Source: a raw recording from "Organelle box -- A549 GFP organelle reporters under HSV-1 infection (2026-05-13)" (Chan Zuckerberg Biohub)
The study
Live A549 human lung adenocarcinoma cells, each well carrying one of eight GFP-tagged organelle markers, were left uninfected or infected with mCherry-tagged herpes simplex virus 1 (HSV-1) at MOI 3 and imaged on a spinning-disk confocal.

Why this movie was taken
It is one of 16 infected fields (well C2) with the MAP4 marker; 8 uninfected fields (well D2) are the control. The collection records organelles, cell shape, viral signal and nuclei together over time; this field was not chosen for what it shows. Four panels of one field: top left, GFP-MAP4 (microtubules), a maximum projection that may not span the cells' whole depth; top right, label-free phase reconstructed from brightfield, one plane; bottom left, the virus's mCherry, which fills infected cells, one plane; bottom right, Hoechst (DNA), one plane. There are 8 frames, at 0, 3, 6, 9, 12, 15, 18 and 21 h after virus was added; 0.352 µm per pixel. Cells can move, divide or detach unseen between frames. Fluorescence is shown with gamma 0.7 and fixed contrast, and the brightest parts can saturate. Bleaching, drift and focus are uncorrected. Fields of one well may overlap and are not independent replicates.

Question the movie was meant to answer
Do the microtubule marker, cell shape, viral mCherry and nuclear DNA stain change over 21 h after HSV-1 is added, and if so when and in which cells?

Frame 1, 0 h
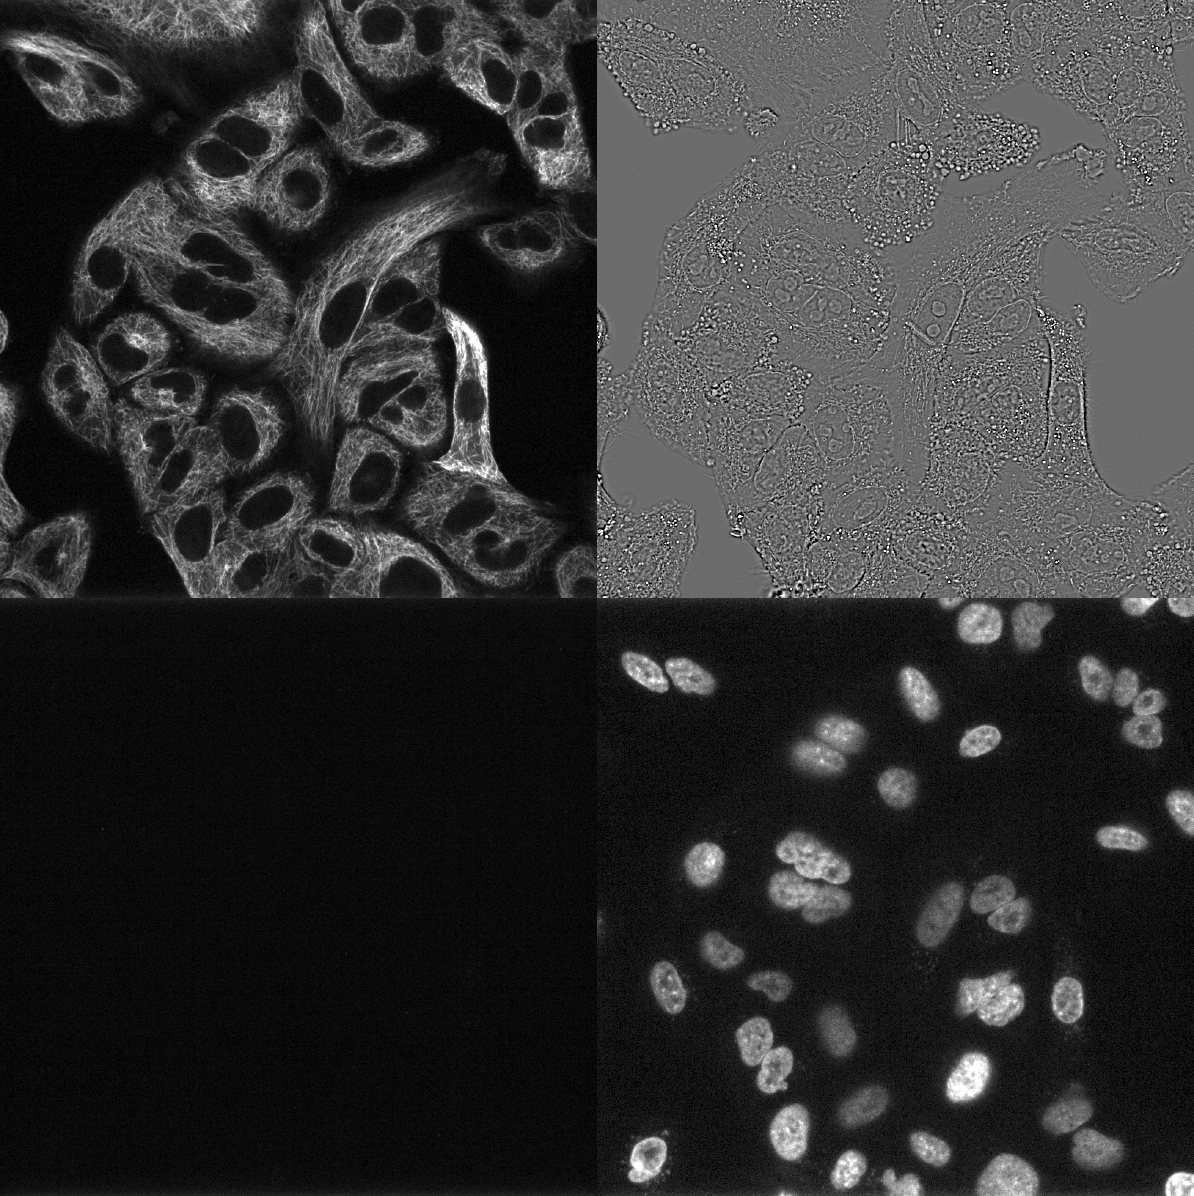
These A549 lung epithelial cells are still in their pre-infection working state, with an intact microtubule network and no detectable viral gene expression. MAP4 binds along the microtubule lattice and stabilises it, so GFP-MAP4 traces the tracks that carry organelles and help hold cell shape. Here it marks fine filaments that run through the cytoplasm, curve around the nuclei and leave them dark. The large spread cell mid-field gathers its filaments into long parallel arrays, while a narrow neighbour is much brighter, probably because it is thicker or expresses more marker.

In other work, incoming HSV-1 capsids ride dynein along microtubules to nuclear pores and release their DNA; viral replication compartments then enlarge and push host chromatin toward the nuclear rim, and the microtubules are reorganised. The experiment asks whether, and in which cells, such changes accompany the virus's mCherry.

The mCherry panel is at background, as expected before new viral protein accumulates; it cannot show which cells have taken up virus. Hoechst shows mostly oval interphase nuclei with textured chromatin and dark nucleolar gaps. Several cells hold paired or lobed nuclei, so those shapes predate infection. Phase shows flat, attached cells, several already ringed by small blebs or vesicles, as some uninfected cells also are at this time, so blebbing alone should not later be credited to the virus.

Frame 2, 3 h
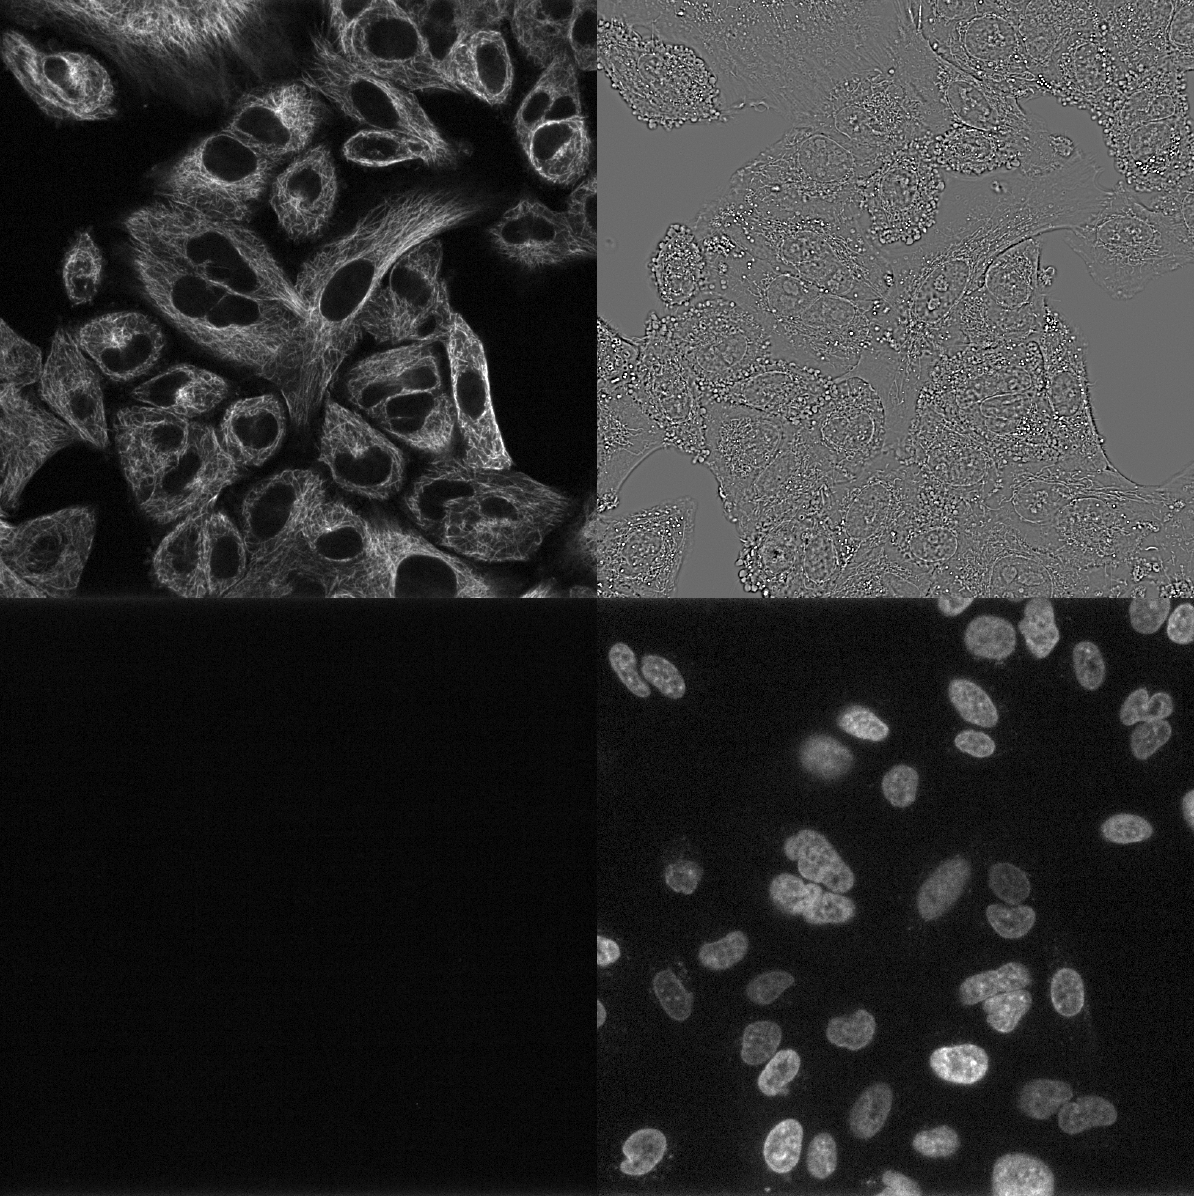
The infected culture is still in the silent early part of the HSV-1 cycle: mCherry stays at background in every cell. In other work, capsid transport and the first viral transcription fall within these hours, and immediate-early protein can be seen in nuclei at 3 h (PMC2882321), so this does not mean infection has failed; reporter protein probably has yet to accumulate and mature.

The cells keep a working cytoskeleton. GFP-MAP4 still resolves continuous filaments around the nuclei, and the large mid-field cell keeps its parallel arrays while cells shift and spread cells extend in from the left edge.

One cell at the left margin of the colony is the exception: where a broad, spread cell stood at 0 h there is now a small, bleb-ringed body, separated from its neighbours, with a smaller, dimmer nucleus. It still holds fine microtubules and an intact nucleus, so it has contracted rather than visibly died. Stress or early infection could explain this; it lacks mCherry, so the two cannot be told apart.

Hoechst is dimmer, but the chromatin stays textured and is not pushed to the rim. Typical nuclear signal falls by about a third here and by a fifth to a quarter in three uninfected fields, so most of the dimming is probably dye loss, bleaching or focus rather than viral remodelling.

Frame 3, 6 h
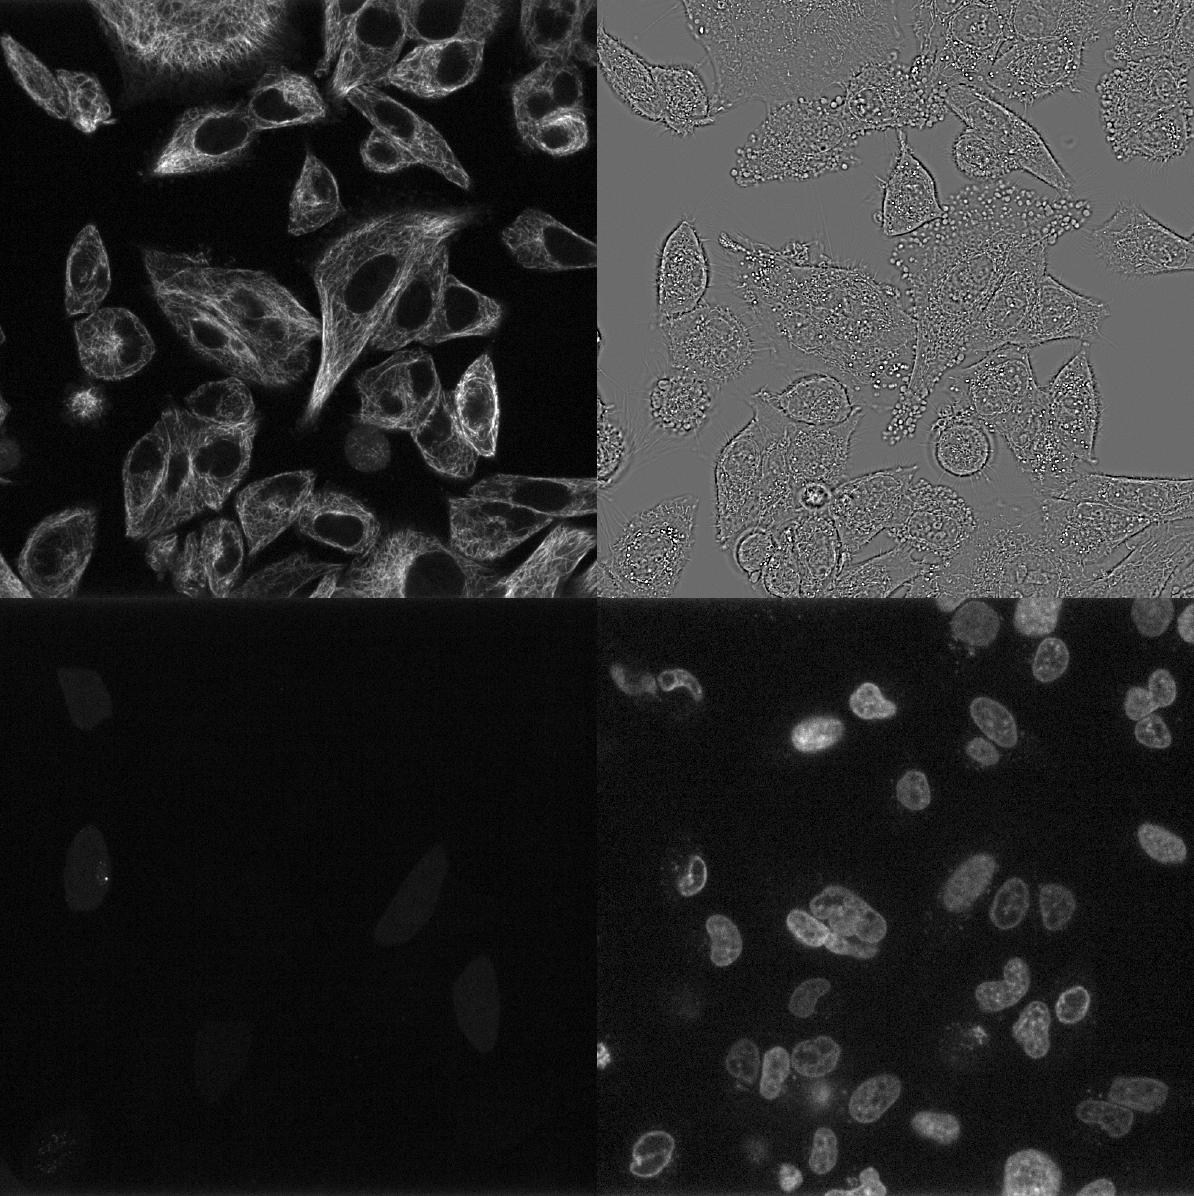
The infection has now reached visible viral gene expression: faint mCherry fills about six scattered cells, while most stay at background. Uneven viral dose or slower expression could explain this.

In most of these cells chromatin has also moved, with Hoechst outlining the nuclear rim around a dimmer interior; one small nucleus near the top left is a bright crescent. This fits viral replication compartments displacing host DNA, though the compartments themselves are unlabelled. No uninfected field shows such rims at this time. The small contracted cell at the left margin is one of the positives, elongated and rich in filaments, so its contraction has not killed it. Microtubules persist in all of these cells but curve around the cell edge and nucleus, strikingly so in the narrow, bright-MAP4 cell.

The colony has loosened more widely. Cells retract and open gaps, including many without mCherry, and the area they cover falls from about 84 to 77% while uninfected fields keep spreading. Infection not yet visible as mCherry may therefore contribute. One retracted, blebbing cell at lower left has drawn its microtubules into a star. A smooth, round cell without mCherry has mostly diffuse GFP-MAP4 and clumped chromatin only partly in the focal plane, and another at the left edge holds bright condensed chromatin; mitosis fits these at least as well as death.

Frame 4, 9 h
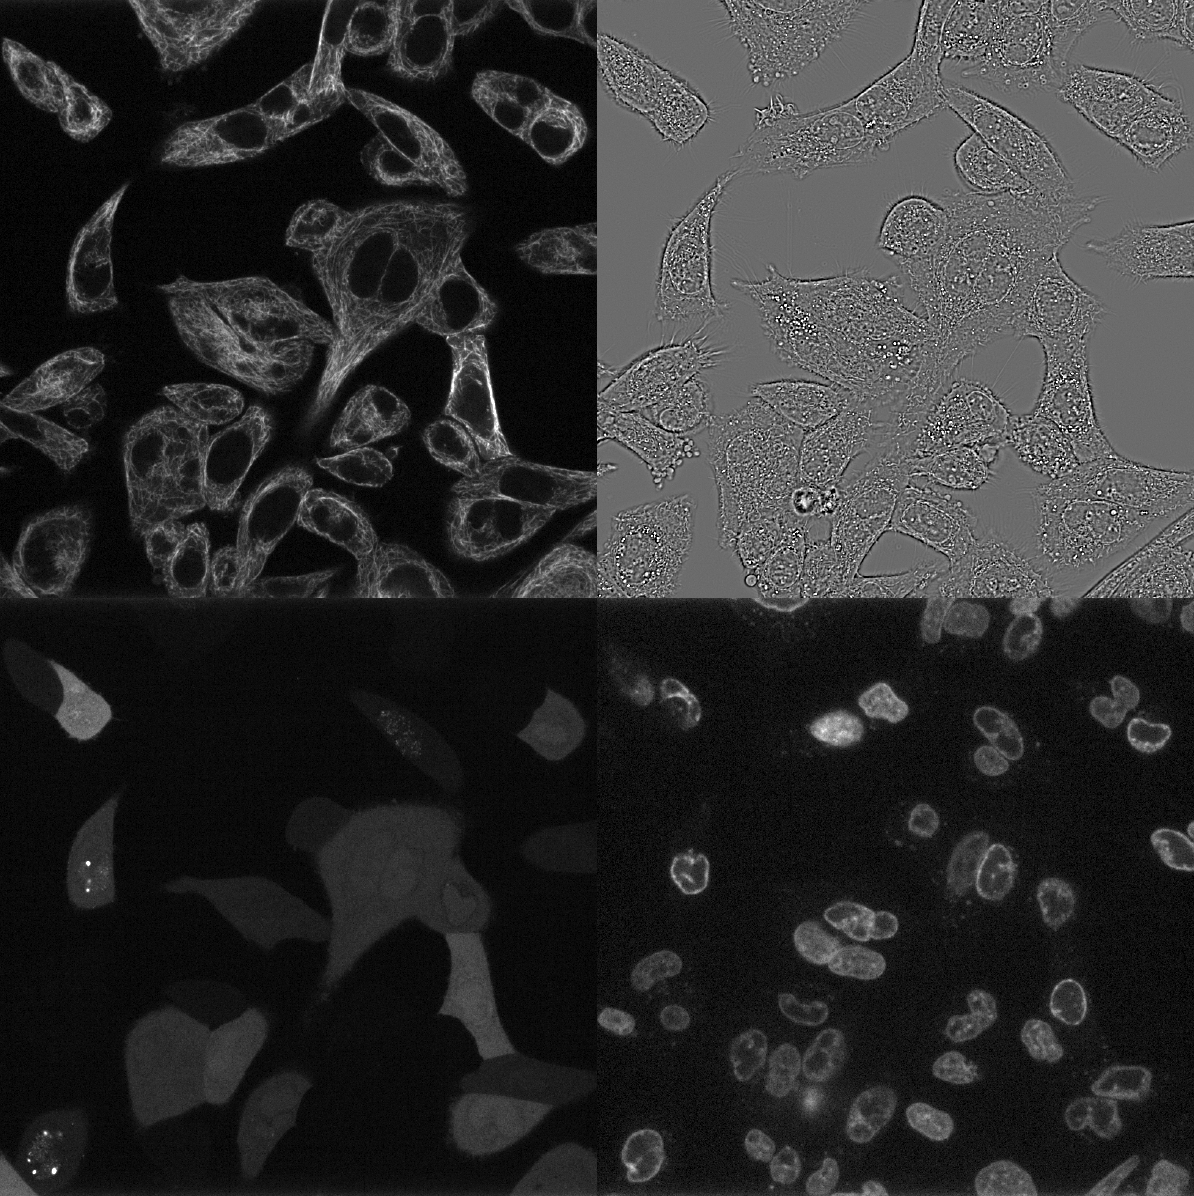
Viral gene expression has now spread through much of the colony and is rising unevenly: diffuse mCherry marks well over a dozen cells, with the narrow bright-MAP4 cell and one of the top-left pair among the brightest. Simultaneous inoculation with different onset times could explain this, so it need not mean cell-to-cell spread.

The large mid-field cell has probably fused with its infected neighbour. At 6 h mCherry filled only that neighbour and each cell had its own nucleus; now the two nuclei lie side by side and mCherry is even from one end of the body to the tail. Overlapping cells should still show their separate levels, so shared cytoplasm is the better reading.

A few cells also hold bright mCherry puncta, and most of these lie inside the Hoechst outline, as in the left-margin spindle cell and the elongated cell near the top. They are therefore probably nuclear assemblies of viral protein rather than lysosomal material.

More mCherry-positive nuclei show Hoechst at the rim around a dim interior, while the negative cells at upper left keep textured chromatin, supporting virus-linked displacement. Microtubules remain filamentous, bundled along the edges of the narrow cell. Blebs have cleared from the large cell and the star-shaped cell has respread its filaments, so individual retraction is reversible even though the colony covers less ground than at 6 h.

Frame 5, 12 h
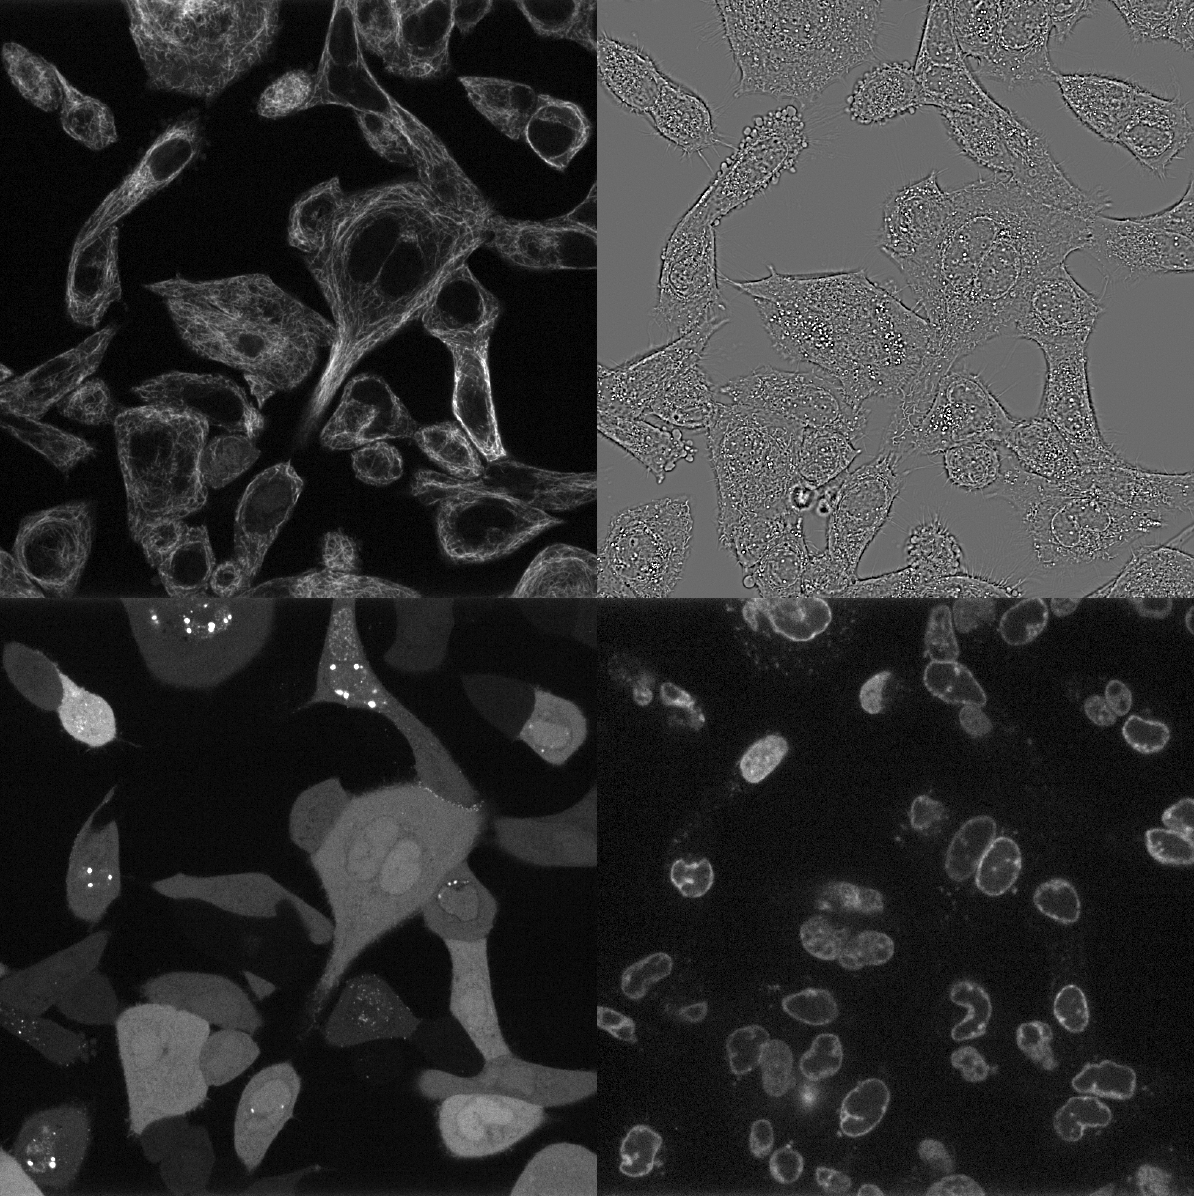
Viral gene expression is now rising steeply: diffuse mCherry has brightened in most cells that had it at 9 h, roughly threefold in the large fused cell, and has appeared in many more. It is also enriched in several nuclei, including both in the large cell, so the tagged protein probably enters or is retained there. Bright puncta mark more cells and again lie mostly within or along the Hoechst outline, notably in the strip-like cell and the big cell at the top. A beaded row lines the large cell's border with its upper neighbour. In other work HSV-1 delivers virions to cell junctions (PMC8704881), but these beads are not proven virions.

About half the nuclei are now Hoechst-rimmed, against almost none in uninfected fields. The elongated, mCherry-negative cell at upper left keeps bright, textured chromatin, strengthening the link to infection. Yet this cell and a rounding neighbour with barely any mCherry retract and bleb, so shape change does not track mCherry.

Microtubules still bundle around the large cell's nuclei and into its tail. In one mCherry-positive cell at lower left, which has shrunk, GFP-MAP4 has become diffuse, and in another near the bottom it now fills the nucleus while filaments remain around it. In other work the viral protein ICP0 dismantles microtubule networks (PMC2882321), a possible cause.

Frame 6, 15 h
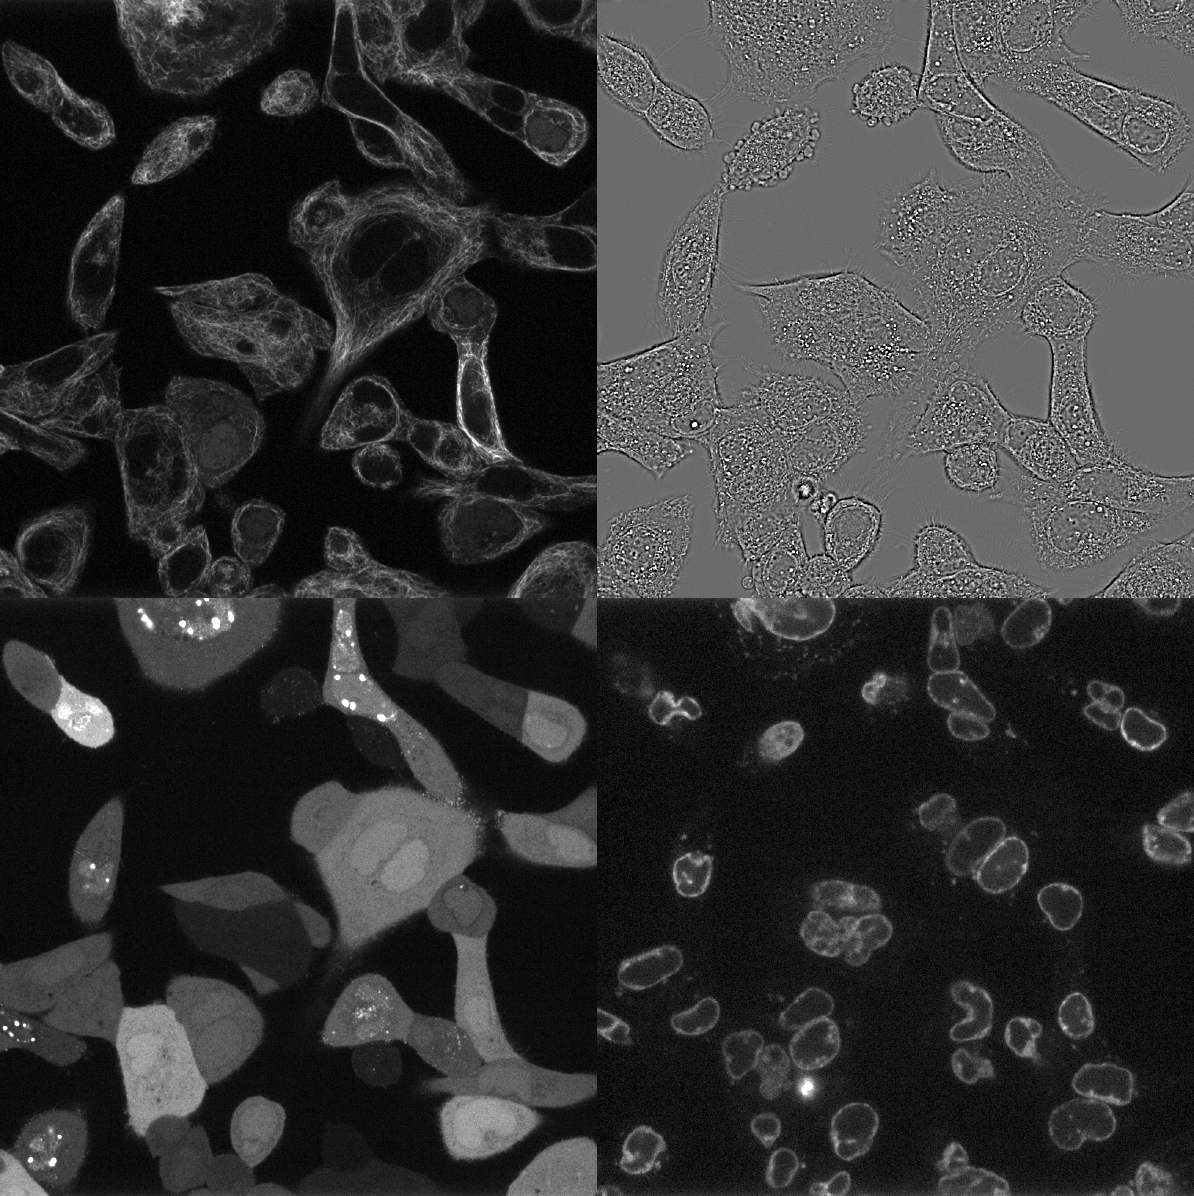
Infection now reaches late responders while early ones slow or remodel further. mCherry becomes clear in the multilobed-nucleus cell left of the large binucleate cell, and in the blebbing round cell near the top, which had therefore rounded while its reporter was barely detectable. The elongated upper-left cell stays negative with textured chromatin, yet still shortens and blebs, so either stress or infection that the reporter does not yet show is possible.

Two infected cells at lower left, the shrunken one and its upper neighbour, have probably fused. At 12 h they differed in mCherry and a dark gap lay between them; now one even signal surrounds two nuclei, and GFP-MAP4 is diffuse across the body. mCherry deposits have grown in several cells, within the nucleus in some and in the hollow of the nucleus in the triangular cell below the large one.

The large cell's diffuse mCherry rises by only about a third after roughly tripling by 12 h. Its tail thins and mCherry no longer fills the tip, though GFP-MAP4 still faintly traces it, and curved bundles remain around its nuclei. Beads are now scattered along its border, including where a neighbour has pulled away. In a few infected cells GFP-MAP4 fills the area outlined by Hoechst. In one of the upper-right pair the cell is still elongated with filaments around a sharply outlined nucleus, which suggests marker inside the nucleus more than cytoplasm projected over it.

